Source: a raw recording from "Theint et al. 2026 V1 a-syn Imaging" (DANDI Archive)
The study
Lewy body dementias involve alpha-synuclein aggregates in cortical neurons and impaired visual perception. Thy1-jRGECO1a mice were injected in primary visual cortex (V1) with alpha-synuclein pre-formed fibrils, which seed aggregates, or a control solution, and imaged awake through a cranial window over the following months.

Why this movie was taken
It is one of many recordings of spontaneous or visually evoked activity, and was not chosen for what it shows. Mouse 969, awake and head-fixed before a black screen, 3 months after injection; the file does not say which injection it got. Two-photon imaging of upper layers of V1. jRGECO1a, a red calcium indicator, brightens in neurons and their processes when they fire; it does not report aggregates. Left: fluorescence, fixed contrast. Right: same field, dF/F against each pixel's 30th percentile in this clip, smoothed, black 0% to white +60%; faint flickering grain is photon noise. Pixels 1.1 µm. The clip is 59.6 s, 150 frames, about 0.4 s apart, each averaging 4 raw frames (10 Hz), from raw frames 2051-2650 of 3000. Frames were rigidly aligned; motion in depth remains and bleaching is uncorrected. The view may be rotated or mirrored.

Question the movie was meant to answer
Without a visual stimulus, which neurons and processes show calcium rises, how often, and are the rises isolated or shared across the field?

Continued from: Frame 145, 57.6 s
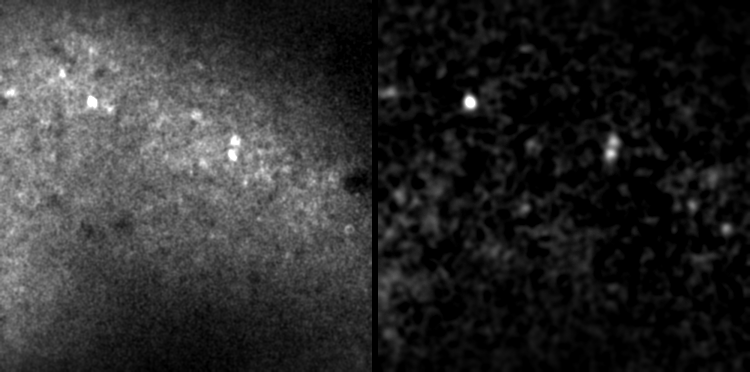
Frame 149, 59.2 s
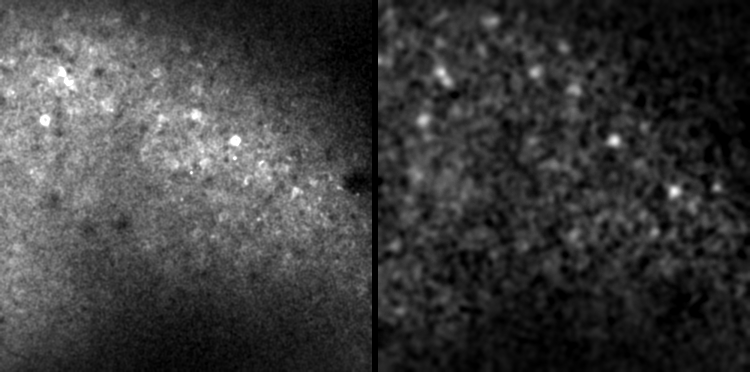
V1 keeps firing in small, shifting groups, then enters another broad rise by 59.2 s. The single neuron that dominated at 57.6 s is weaker in the same place at 58.0 s and weaker again at 58.4 s. That graded fall fits calcium clearance as firing tails off, so my warning about tissue motion matters less for this cell.

At 58.0 s a neuron about 35 µm away brightens strongly, stays high through 58.8 s, and is weaker at 59.2 s. Lasting over 1 s favours repeated spiking. Another cell about 160 µm from it is strongly raised at 58.4 and 58.8 s, so their firing probably overlaps, and other neurons fire for a single frame at 58.0 and 58.4 s.

At 59.2 s the mesh rises about 8% across much of the field with several scattered cells, including one of the 57.6 s pair, firing again. Puncta are back at their usual brightness, so shared drive, perhaps from arousal, is more likely than motion.

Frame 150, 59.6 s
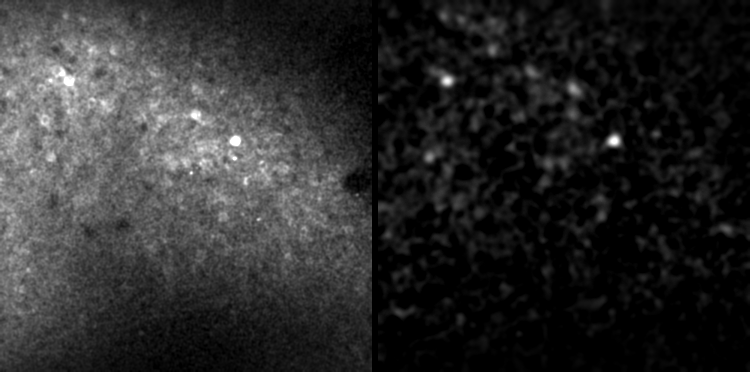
V1 falls from its broad rise back to sparse activity within 0.4 s, while two neurons about 195 µm apart grow stronger. Because both cells were already active at 59.2 s and climb in place as the mesh drops, continued spiking is the likeliest cause, and their firing probably overlaps. One belongs to a touching pair whose other member, active at 57.6 s, has shown no rise since 58.0 s, so neighbouring cells need not fire in step.

Two other strong cells fall to weak or near baseline, as expected when brief bursts end, and one body returns to the dim ring it shows at rest. The puncta hold steady as the mesh falls, so shared drive probably ended. The neuron that led at 0.0 s is modestly raised again.

Across the clip, most rises are brief and belong to one or a few scattered neurons, while the mesh swings up and down across the whole field. Nothing here shows which injection the mouse received.

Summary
Upper-layer V1 works here as a mesh of processes and scattered, probably pyramidal neurons. Spiking admits calcium, jRGECO1a brightens, and pumps and buffers then clear the calcium. In V1 of anaesthetised Thy1-jRGECO1a mice the signal halves in about 0.11-0.18 s (PMC6181368), so a burst can vanish between two frames here. With no stimulus, recurrent, thalamic and arousal inputs probably supply the drive.

V1 was mostly sparsely active, with strong signal passing among small sets of cells within about a second. The neuron that led at 0.0 s was the busiest, rising about ten times, including at 10.8, 12.0, 29.2, 40.0 and 41.6 s. The mesh swung across the whole field, up about 6-11% near 6.0, 7.2, 12.0-13.6, 27.2, 41.6-42.0 and 59.2 s, and down 13% at 14.4-14.8 s, when no cell was raised. Tiny calcium-insensitive-looking puncta kept their brightness through most of these swings, so neither illumination nor depth explains them. Clear tissue motion occurred at 12.0-12.4, 13.6 and 57.2-57.6 s. Two distant cells were climbing at the end.

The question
The movie answers it largely. Among about 110 soma-sized sites that rose at least once, the typical one rose twice in the minute and the busiest 8-10 times; weak or merged rises make these counts approximate. Usually about two sites were up at a time, so most rises were isolated or in small groups. Sharing exists too: co-activation varied more than independent firing predicts, more cells were active when the mesh was up, and about ten rising at 6.0 s exceeded chance at most detection thresholds. Other groups, such as 38.4 and 58.4 s, did not. The mesh rose repeatedly, but no single axon or dendrite was securely followed. Arousal and movement were not recorded, so the source of shared drive is a guess. Nothing identifies the injection.

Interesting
First, two cells about 110 µm apart rose together at 10.8-11.2, 12.0, 40.0 and 56.4 s, and the quieter one showed no other rise except a weak one at 57.2 s. Close neighbours sometimes fired together, as at 52.4 s, yet correlation was no higher at 20-40 µm than farther apart. This could mean small subnetworks not set by distance, but among thousands of pairs one such match could be luck, so I am unsure. A longer recording with shuffled controls would test it.

Second, a central neuron is a ring near baseline at 33.2 s but a filled, bright body at 7.6 and 59.6 s. Since its ring stays in view when quiet, strong firing is likely, with indicator glow around the nucleus blurring inward. I am fairly sure of firing. Simultaneous cell-attached recording would calibrate spikes and clearance.

Third, the tiny bright puncta hold their places while the mesh swings. They could be lysosomal jRGECO1a, known from other work to co-label with LAMP-1 (PMC4846379), or autofluorescent lipofuscin; I am unsure which. Spectral imaging and LAMP1 staining would separate these, and a phospho-synuclein stain would test any link to aggregates.

